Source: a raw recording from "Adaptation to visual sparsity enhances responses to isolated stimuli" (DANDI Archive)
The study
The authors image genetically targeted neurons of the motion-vision pathways in living, head-fixed Drosophila viewing light and dark patterns. They ask whether and how these neurons adapt to stimulus sparsity, that is, whether contrast changes are rare and isolated or dense.

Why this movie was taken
It is one of many recordings across cell types, here Mi1, medulla cells of the ON (brightening) pathway. The female (2-7 days old; genotype listed as +;UASGC6f;R19F01) expresses GCaMP6f, brighter with more calcium. One two-photon plane of optic lobe, 930 nm excitation. Top: fluorescence. Bottom: change from each pixel's clip median (grey none, white brighter, black dimmer). The clip is the first minute (0 to 59.69 s, 195 frames) of 13 min; 4 raw frames are averaged per frame, about 0.31 s apart at the stated 13 frames/s (the file also carries a conflicting rate of 3). Stimulus identity and times, and scale, are not recorded. Background was subtracted and the image smoothed; alignment jumps were undone in 53 raw frames. Speckle is photon noise; remaining whole-image jumps or paired black and white edges may be motion, and faint stripes stray stimulus light. Orientation may be rotated or mirrored. The clip was not chosen for its content and may be uneventful.

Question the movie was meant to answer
Does calcium in Mi1 neurons change during visual stimulation, and if so where and when in the field?

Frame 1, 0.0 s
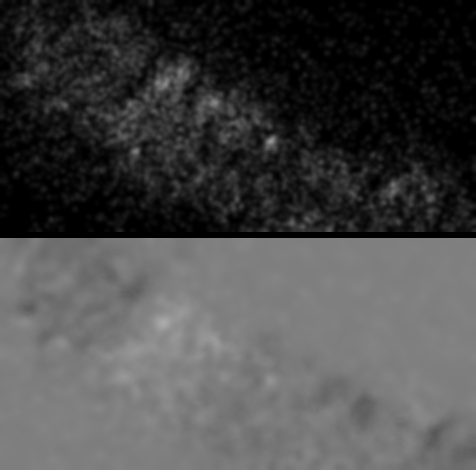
Mi1 neurons carry brightening signals through the fly's medulla. There is about one per column, so neighbouring cells look at neighbouring points in space and the array forms a map of the visual scene. From other work, the lamina cell L1 releases inhibitory glutamate onto Mi1 and releases less when its point brightens. Mi1 then depolarises, calcium enters, and its cholinergic terminals drive T4, the first direction-selective ON cells. GCaMP6f reports that calcium, smoothed over a few hundred milliseconds. The experiment asks whether Mi1 responses depend on how rare or crowded contrast changes are.

At the start, the labelled arbors form a dim, patchy oblique band of neuropil, with little signal on either side. The patches are probably columnar arbors or terminals, but their medulla layer can't be assigned here. Calcium is uneven: a cluster in the middle of the band sits modestly above its own clip median, while several patches toward both ends sit below theirs. That would fit one group of neighbouring columns being more active than the rest, as a retinotopic map allows. A small shift of the tissue or focal plane could produce similar differences, and one frame can't separate these, or show whether any stimulus is on.

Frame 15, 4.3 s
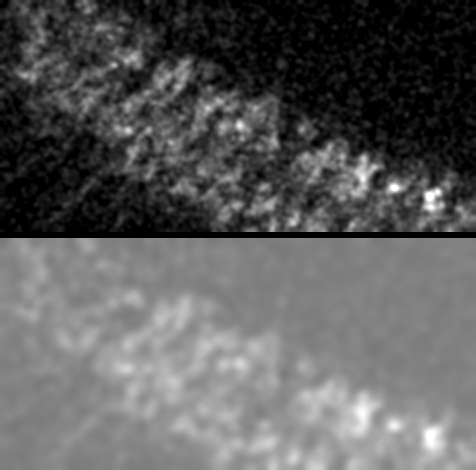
Calcium in the Mi1 array rises, falls and rises again within about four seconds, and these swings dwarf the unevenness at the start. By 0.6 s most of the labelled band is above its clip median. The rise persists at 1.5 s, breaks into patches by 2.2 s, and by 3.7 s the middle has sunk below its median, while one end still holds some signal. At 4.3 s the whole band jumps within one frame, from slightly below its median to about twice it, strongest mid-band and in a few compact patches at the opposite end.

The two rises probably have different causes. The speckle outside the neuropil, probably stray light from the display, stays weak through the first rise but nearly doubles by 4.3 s. A broad brightening that releases all these columns from L1 inhibition therefore fits the second, abrupt rise. The first has no such sign. The onset of scanning or light seen before the recording could have raised calcium, which then drained unevenly from one end to the other. The patches keep roughly their places, arguing against sideways motion; a focus shift could still contribute a little.

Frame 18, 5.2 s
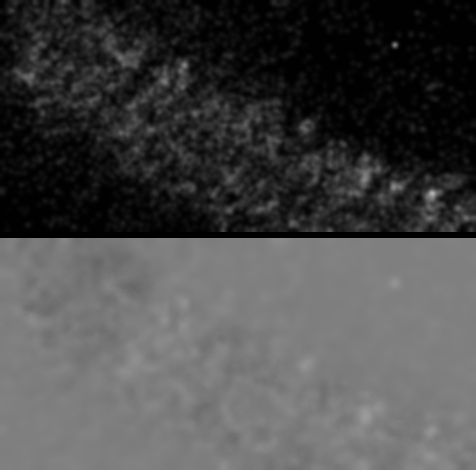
The Mi1 array loses its raised calcium quickly, ending the second band-wide rise. Calcium stays high across the arbors at 4.6 s, although the brightest compact patches at one end have begun to fade. By 4.9 s the array has lost about two-thirds of its excess, and by 5.2 s it is slightly below the clip median. The end away from the compact patches dips lowest, while a few of those patches remain near theirs.

The fall begins while the light is probably still on, because speckle outside the band is as strong at 4.9 s as at 4.3 s and only weakens at 5.2 s. Part of the loss is therefore probably Mi1's response to sustained light decaying by itself, with returning L1 glutamate finishing it once the screen darkens. From other work, Mi1 calcium answers light onset with a transient that settles to a lower plateau and returns to baseline at light offset [PMC13211874]. With calcium entry reduced, pumps and buffers clear the remainder; GCaMP6f's own decay means Mi1 voltage could have dropped sooner. Most patches fade in place, so sideways motion explains little of it.

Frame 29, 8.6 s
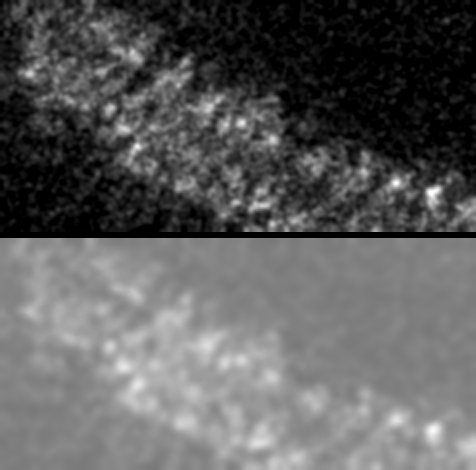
The Mi1 array is cycling in calcium, following a display that probably alternates between light and dark. The fall continues to a band-wide low at 5.8 s. Calcium then climbs steeply to high at 6.5 and 6.8 s, slips below its median at 7.4 s, is low again at 8.0 s and high at 8.6 s. Speckle outside the band steps up and down with the same period, each bright step lasting about one second of every two. It is already strong at 6.2 s while calcium is still below its median. Light leading calcium by about a frame is what a visual response should show, and random focus drift would not. Each dark phase would restore L1's glutamate inhibition.

Both later lows look deepest in the same row of spaced patches along one edge. These are the arbors with the strongest baseline signal, and their fractional loss is only slightly larger than that of their neighbours. The cells are not fully synchronous: the end that held calcium longest at 5.2 s fades first by 7.4 s, while mid-band peaks at 6.8 s. So the cycle is shared, with small local differences in timing.

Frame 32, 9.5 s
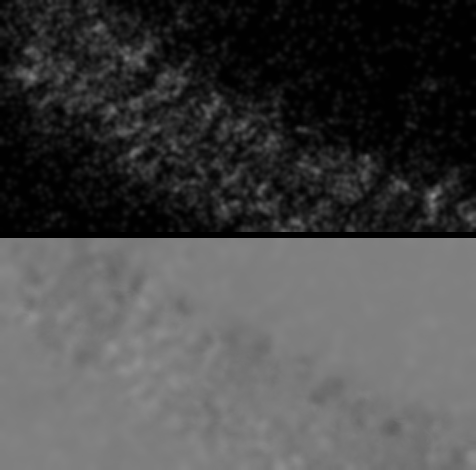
The Mi1 array ends its third rise since 4 s, again probably because the depolarising drive has stopped. Calcium is still high across the arbors at 8.9 s, falls sharply by 9.2 s, and lies below its clip median by 9.5 s. The speckle attributed to the screen is full at 8.9 s, weaker at 9.2 s and gone by 9.5 s, so darkening and the return of L1 glutamate account for most of this drop. High phases near 4.5, 6.7 and 8.8 s, each with its own bright step, make a repeating light-dark stimulus the simplest driver; an internal rhythm or periodic tissue movement would not brighten the empty field.

The cells don't switch off together. The end with the compact bright patches is already dimming by 8.9 s, while arbors at the far end are as high or higher and keep more calcium at 9.2 s. Over the flashes this amounts to a lag of only 0.1 to 0.2 s between the ends. Local differences in response could cause it, and the line-by-line laser scan explains part. Individual arbors fade in place, so sideways motion explains little.

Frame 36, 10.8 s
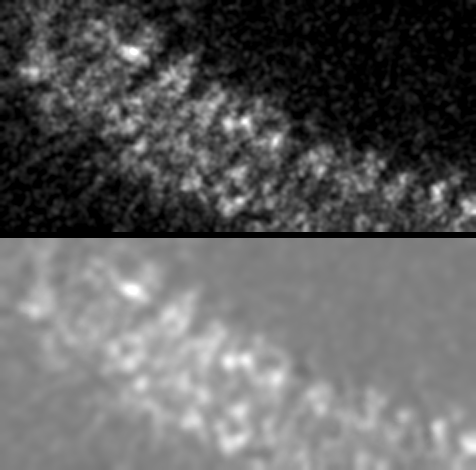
The Mi1 array goes through another low and starts a fourth shared calcium rise, driven by the next brightening. Calcium falls below its clip median by 9.8 s, with the largest loss again in the well-labelled row of arbors along one edge, and stays low at 10.2 s. It then rises across the band at 10.5 s and more strongly at 10.8 s. A trough near 10 s keeps the two-second cycle.

Speckle outside the arbors is already stronger at 10.2 s. Tissue movement disturbs that frame, but the same lead appeared at 6.2 s. Light therefore probably arrives before calcium rises, as expected if reduced L1 inhibition lets Mi1 depolarise.

Mid-band arbors along the edge lead at 10.5 s, while a compact arbor at one end brightens strongly by 10.8 s, so recruitment is again slightly uneven. Fine strands crossing beside the band also brighten. They keep fixed places and run in line with the columns, so they are probably Mi1 axons rather than stripes of stray light.

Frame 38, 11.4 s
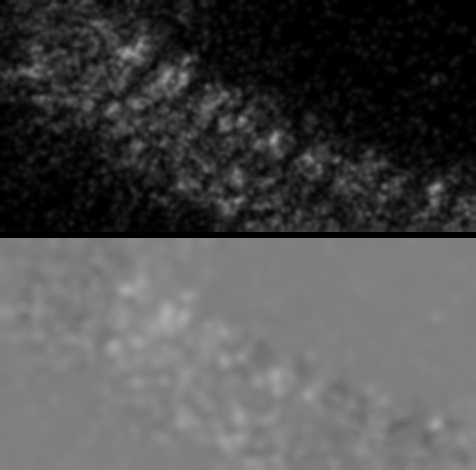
The Mi1 array ends its fourth shared calcium rise, which peaks near 10.8 s, on schedule for the two-second cycle. Calcium is already lower across the arbors at 11.1 s and close to its clip median by 11.4 s, so clearance again takes about 0.6 s. The compact arbors that were brightest near both ends lose the most in the first step, while several mid-band arbors along one edge stay modestly above their medians. Such unevenness could reflect local differences in response or decay.

Speckle outside the arbors is still raised at 11.1 s and drops clearly by 11.4 s, so Mi1 calcium begins to fall before the screen darkens. The same order was plain at 4.9 s and present at 7.1 s, which makes it a repeated feature rather than one odd frame. Part of each decline is therefore probably a response fading during sustained light, as Mi1 shows to longer flashes in other work [PMC13211874], with returning L1 inhibition finishing it. At this sampling the share of each can't be measured. The axon-like strands beside the band fade too.

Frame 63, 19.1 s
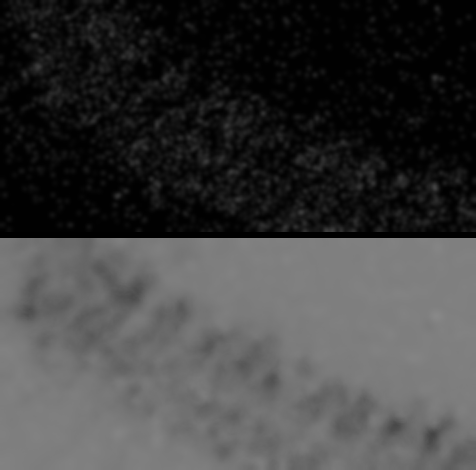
The Mi1 array follows three more light-dark cycles and then stops, because the flashes themselves probably end. Calcium is high at 12.6 to 12.9, 14.8 and 16.9 s and low at 12.0, near 14 and at 16.0 s, making seven rises since 4.3 s with a period close to 2.0 s. Speckle outside the arbors steps up with every rise and leads it. In other flies of this dataset the same seven steps occur on the same schedule, and calcium in L1 and in the OFF cell Tm1 runs in the opposite phase, high in the dark. That is the opposition expected if L1's dark-phase output inhibits Mi1.

The next brightening would be due near 18.3 s, but neither speckle nor calcium rises. Calcium instead keeps sinking, to about a quarter of its median by 19.1 s, lower than in any dark phase so far, with no brief rise between. A dark screen that lasts longer, with L1 glutamate holding Mi1 inhibited, explains this best. Fluorescent structure looks altered as well, so a focus shift may deepen the low.

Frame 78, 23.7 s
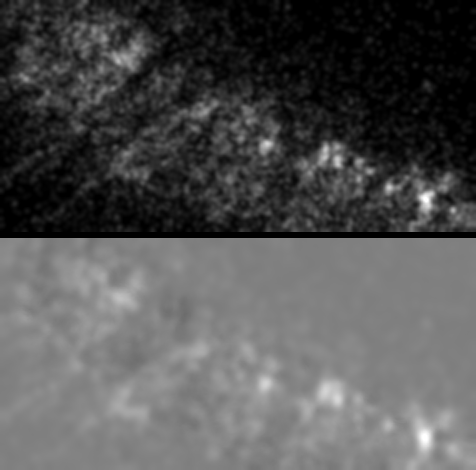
The Mi1 array has switched from a shared rhythm to local recruitment, with calcium rising at one end and only later across the rest. The array is still low at 19.7 s. By 20.6 s a group of neighbouring columns at that end is rising, and it strengthens and spreads until 22.2 s while most of the band remains low. Its border, fairly sharp, runs across the band along the columns, as expected if light reaches one part of a retinotopic map. A compact group much further along starts by 22.2 s and stands out at 22.8 s. By 23.7 s the first group is fading, and the middle and opposite end are up, with the far end strongest.

The stimulus has probably changed to a moving edge or spatial pattern, crossing the map in about three seconds. The columns just beyond the first group rise only weakly and still sit near their median, so a single smooth sweep fits imperfectly. A focus change alone would hardly produce this sequence, although the tissue is displaced near 21.5 to 21.8 s. The strands strengthen from about 23.1 s, along with the mid-band arbors, which favours axons.

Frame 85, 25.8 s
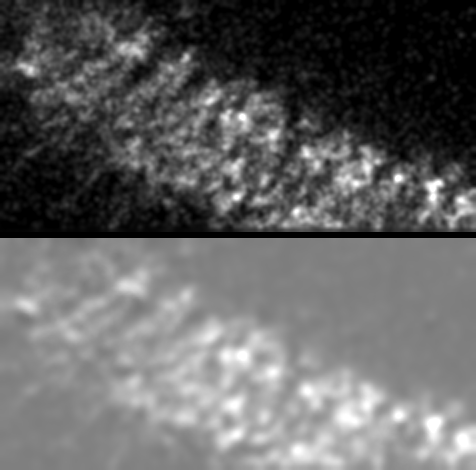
The Mi1 array moves from local recruitment to a broad, high-calcium state, built up column group by column group over about two seconds, unlike the fast shared rises earlier. The far end leads, its compact arbors brightest around 24.0 to 24.6 s and slightly lower afterward. Mid-band arbors climb steadily through 25.5 s. The columns that rose only weakly by 23.7 s fill in last, by 25.5 to 25.8 s, while the first group stays modest and gains again by 25.8 s.

This order runs back toward the end that fired first, so a bright edge or pattern moving over the eye probably releases successive columns from L1 inhibition. Several overlapping bright patches could also explain it, and the persistence suggests that light stays on many of these columns. Tissue movement near 25.5 s may sharpen the last frames, but the middle was already rising before it.

The strands beside the band stay visible through this build-up, as axons of active columns would.

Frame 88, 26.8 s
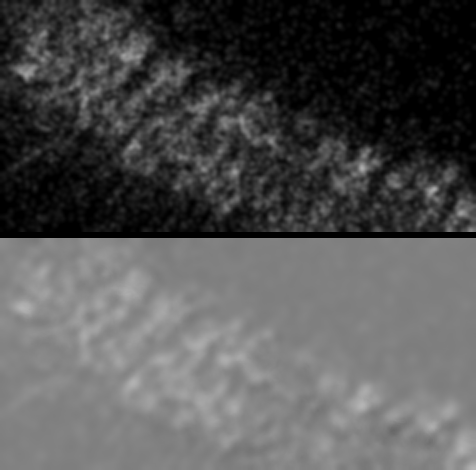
The Mi1 array is losing much of its broad, high-calcium state, probably because the light holding these columns released from L1 inhibition has dimmed or moved on. Calcium stays high across most of the band at 26.2 s, with the end that fired first still gaining. It then drops sharply at 26.5 s and again by 26.8 s, to about a quarter of its excess.

The far end, which led this rise, falls first and is nearest its clip median by 26.8 s, with a few arbors still clearly above. Mid-band arbors and the first end remain modestly raised. First on, first off fits a pattern passing over the map, but a build-up of two seconds followed by a loss within about 0.6 s also suggests a shared darkening. The fall stops well above the lows of the flash period, so L1 inhibition probably returns only in part.

Arbor outlines look altered at 26.8 s, so a focus shift may deepen the loss. The strands beside the band dim less than the arbors.

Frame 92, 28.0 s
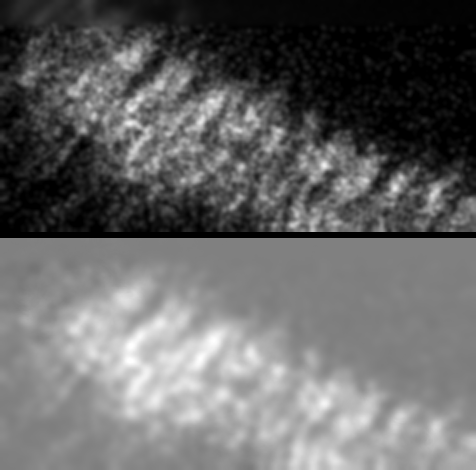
The Mi1 array reverses its calcium loss and refills in about a second, most likely because light is again releasing columns from L1 inhibition. The far end leads: it edges upward at 27.1 s, and by 27.4 s its compact arbors stand out, with a smaller rise in nearby mid-band arbors. Columns at the end that fired first rise by 27.7 s, while those between them and the middle stay low. These fill in last, and by 28.0 s that part of the band is among the strongest.

The far end also led the previous build-up, and the intermediate columns again joined late, so a repeating spatial pattern probably crosses the map, this time faster.

The earlier steps are the safer evidence. The tissue is clearly displaced at 28.0 s and its texture changes from 27.7 s, so a new focal plane may inflate the final jump. Several strands appear beside the band at 27.7 s, possibly for the same reason.

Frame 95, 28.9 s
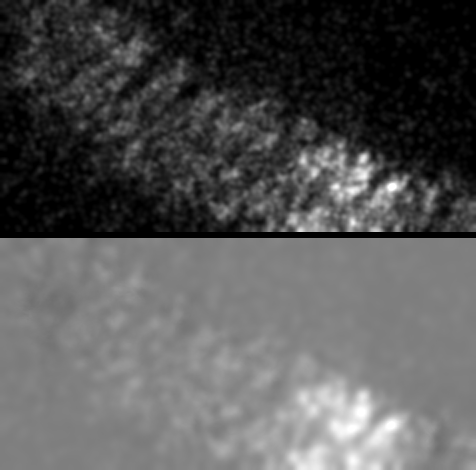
The Mi1 array now carries calcium activity along its map: the active zone moves from one half of the band through the middle toward the opposite end in about 0.9 s. At 28.0 s the strongest columns lie between one end and the middle. By 28.3 s that end is fading and mid-band arbors peak. By 28.6 s the lead has passed to a compact group further along, and by 28.9 s only this group stays high, with an arbor on its forward side newly bright. Columns behind it fall close to their median, and those at the very tip ahead have also faded.

A bright bar or grating stripe crossing the eye would do this, each column regaining L1 inhibition as light leaves. Such ordered activation is the input T4 needs to compute direction. The tissue is displaced through 28.3 s, so the first step is less secure, but focus change alone would hardly dim the middle while sparing neighbours. This strengthens the moving-pattern reading.

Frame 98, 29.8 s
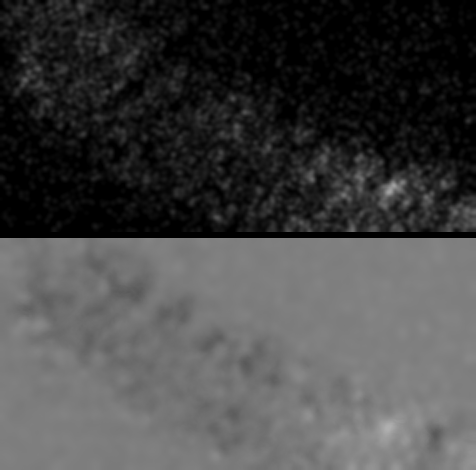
The Mi1 array finishes its travelling wave: calcium activity advances about one more arbor, then dies out near the end of the band. The newly bright forward arbor peaks at 29.2 s, while the compact group just behind it is already fading. This arbor remains the strongest point at 29.5 s and has lost most of its signal by 29.8 s. That order fits the trailing part of a bright bar or stripe leaving successive columns, with L1 glutamate again inhibiting each in turn.

The columns the wave crossed earlier slip from slightly above to below their medians by 29.5 to 29.8 s, and no new group starts clearly behind it. Light has probably left most of these points in space. A faint residue persists around the last arbor and at the tip ahead, so the stimulus may be moving out of the mapped region, or calcium may simply be clearing. Paired light and dark edges at the opposite end suggest slight tissue displacement, so its small bright patch is not good evidence of activation.

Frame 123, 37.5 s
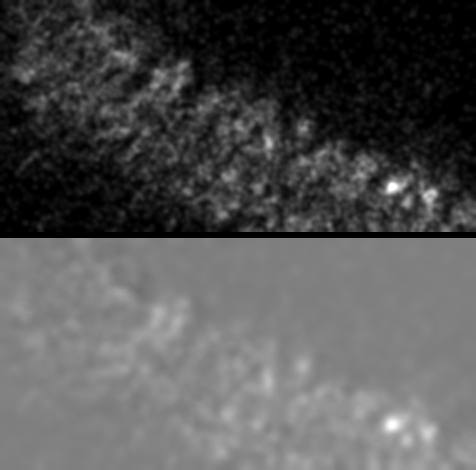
The Mi1 array gives one brief local pulse, then carries weak calcium activity slowly along its map, and finally rises almost everywhere. At 30.5 s the exit end of the last wave lights up again, its compact arbors more than twice their median, while the starting end stays low. The pulse has halved by 30.8 s and is gone by 31.1 s. Light probably returned to that patch of the scene for a moment.

A slow sweep follows. The tip of the starting end rises at 31.1 s, its half of the band by 32.9 s, mid-band leads at 35.1 s, and the compact arbors near the exit end stand out at 36.3 s and surge by 36.6 s. Most columns only reach about their median, far less than in the fast wave. The crossing takes about four seconds, in the same direction, so a single slow pass of a bright edge or dim pattern fits best. Displacement blurs the steps around 32 s.

By 37.5 s most of the band is above its median, both near the starting end and at the exit end, so light is probably releasing many columns from L1 inhibition. Sharper arbor texture means better focus may inflate this rise.

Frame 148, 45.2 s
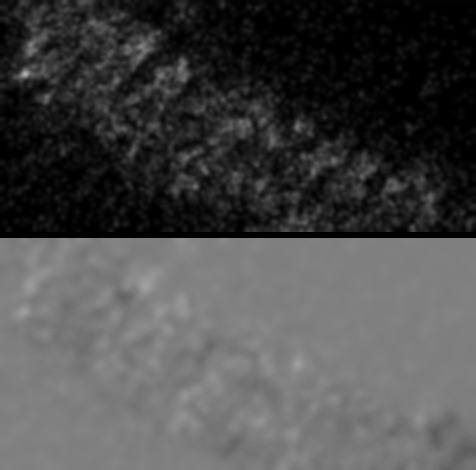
The Mi1 array carries a strong travelling wave in the reverse direction, then gives one brief pulse and falls quiet. Columns near the exit end peak at about 38.0 s, mid-band near 38.9 s and columns next to the starting end at 39.3 s, so activity crosses most of the map in about 1.3 s, much as fast as the wave near 28 s but the other way. A bright bar or edge moving in the opposite direction, releasing each column from L1 inhibition in turn, would do this. Displacement at 39.1 s makes that amplitude unreliable, but the order holds in frames on either side.

By 40.0 s only the starting end stays slightly above its median. Mid-band and exit-end arbors then rise together, peak at 40.9 s and are falling by 41.2 s, probably a short brightening that reaches those columns only. Almost all are low from 41.8 to 44.0 s, and no two-second rhythm resumes.

The starting end begins recovering by 44.3 s, while the rest stays low; modest activity reaches mid-band by 45.2 s, with the exit end still below its median. This resembles the start of another slow sweep.

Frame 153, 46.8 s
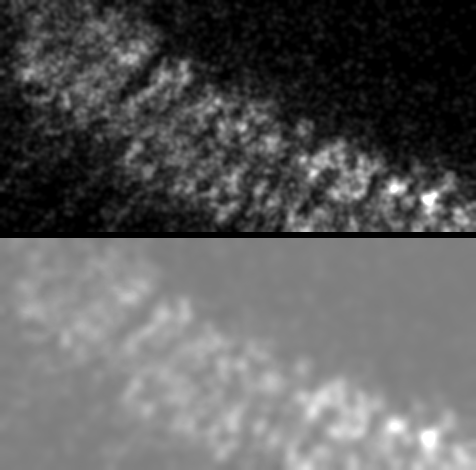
The Mi1 array goes from patchy activity to a broad, high-calcium state in about a second, most likely because brightening releases column after column from L1 inhibition, with the exit end last. Calcium is near its clip median at 45.5 s, with the exit end below. By 45.8 s a narrow mid-band group rises, with patches on both sides of the band lined up along the column direction, as if the arbors of one or a few columns responded together at different depths; a patch at the starting end rises too. Both regions strengthen by 46.2 s while the exit end stays low.

That end then jumps by 46.5 s, and its compact arbors are the strongest by 46.8 s, as mid-band changes little. The order matches the slow sweeps near 22 and 35 s rather than the reversed wave near 39 s, but most columns stay high behind this front, so a broad bright edge or widespread brightening fits better than a narrow bar. Sharper texture may inflate the rise, though arbors already resolved at 46.5 s still gain.

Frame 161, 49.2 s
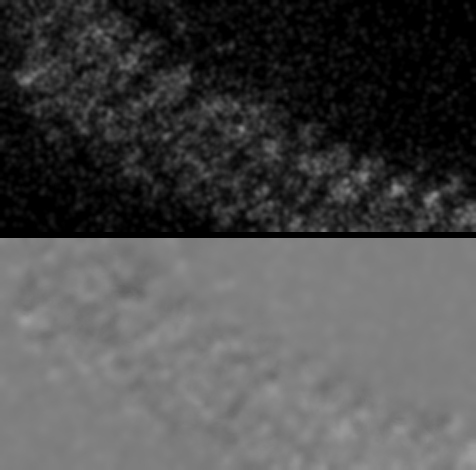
The Mi1 array stays calcium-loaded for about another 1.5 s, passes a second reversed wave to reach one of its strongest shared peaks, and then loses nearly all of it within about 0.6 s. The arbors at the exit tip ease by 47.1 s while columns just inside them lead through 47.4 s. Mid-band arbors climb steeply by 47.7 s, most of the band is high by 48.0 s, and the starting end still gains at 48.3 s as the exit end slips. The peak therefore moves back toward the starting end, in the same direction as the wave near 39 s, though less cleanly because most columns were already high. A bright edge moving that way over lit columns would explain it. Sharper, shifted texture from 47.7 s probably inflates the rise.

By 48.9 s most arbors are nearing their medians, with the largest residue in columns between the starting end and mid-band, and that fades by 49.2 s. A widespread darkening probably restored L1 inhibition. The strands beside the band are clearest at 48.0 s and halve by 48.3 s while arbors stay high; the displaced tissue could explain that mismatch.

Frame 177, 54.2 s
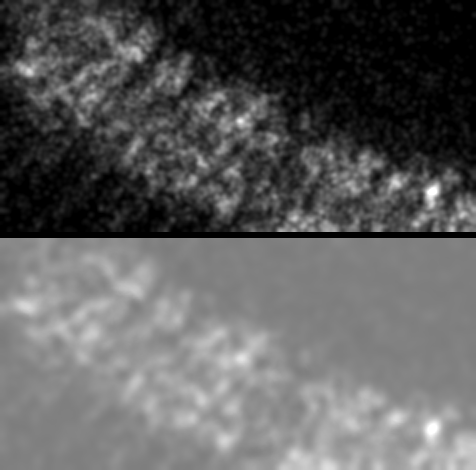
The Mi1 array goes through a sustained calcium low and then refills to a broad high, probably because a dark spell keeps L1 glutamate inhibition on these columns until brightening lifts it. By 50.2 s most of the band is below its clip median, with only the starting end's tip near its own. Calcium is low everywhere by 50.8 s, lowest near 51.1 to 51.4 s and still low at 51.7 s. This resembles the long low near 19 s, so it may mark another change of stimulus.

Recovery begins by 52.6 s, faintly at the starting end and in a compact exit-end arbor, while mid-band is still below its median. The rise then becomes nearly synchronous: the starting end leads slightly at 52.9 s, and by 53.2 s both ends and mid-band are high, with stronger speckle outside the band. Columns between these groups lag by a frame and largely fill in by 54.2 s. A widespread brightening after a weak start at one end fits this better than a narrow pattern crossing the map. Sharper focus may inflate the rise. The axon-like strands brighten with the arbors at 53.2 s and stay visible.

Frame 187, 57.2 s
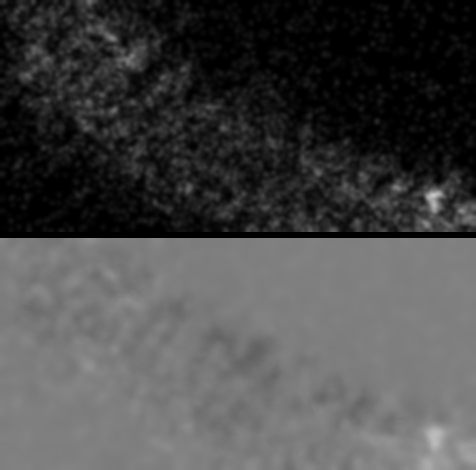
The Mi1 array holds its broad, high-calcium state for about a second, surges to another strong shared peak, and then loses most of it from the starting side toward the exit end. Calcium climbs across the band by 54.8 s and eases slightly at 55.1 s. It surges at 55.4 s, strongest between the starting end and mid-band, and at 55.7 s the columns from mid-band toward the exit end are as strong or stronger. The tissue is displaced at 55.1 and 55.7 s, so a new focal plane may distort these amplitudes.

By 56.0 s the starting end is fading while columns toward the exit end stay high. By 56.6 s most arbors are near their medians, while those toward the compact arbor at the exit end stay raised. By 57.2 s the mid-band edge row is below its median, and only this compact arbor and its neighbours at the tip remain above.

This order suggests a bright edge or bar crossing toward the exit end, the reverse of the wave near 48 s, with L1 inhibition returning behind it. Slower local decay at that end would look similar. A pure focus change fits less well, because recognisable arbors dim while this one persists.

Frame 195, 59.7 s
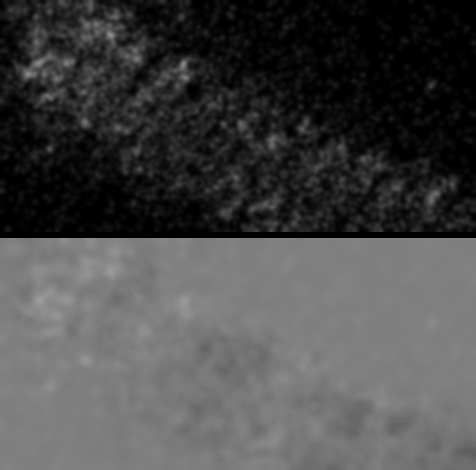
The Mi1 array finishes its calcium clearance, stays low briefly, then begins to recover at the starting end alone, probably because light has returned to only part of the map. The compact exit-end arbor and its neighbours lose much of their excess by 57.5 s. By 58.2 s almost the whole band is below its clip median, with the largest loss in the edge row, and it remains mostly low through 58.8 s, as expected if L1 glutamate again inhibits these columns.

The starting end is slightly above its median by 59.4 s. At 59.7 s it remains about there, with one arbor toward mid-band also raised, while mid-band and the exit end stay low. Several earlier sweeps began here, so this may be another pattern entering the map, though the clip ends before any spread. Sharper texture may inflate the rise, but focus alone fits its restriction to one end poorly.

Over the minute, Mi1 calcium tracks an apparent series of whole-field flashes and then shows ordered local changes that fit moving light. Without recorded stimulus times the later patterns stay inferred, and adaptation can't be tested.

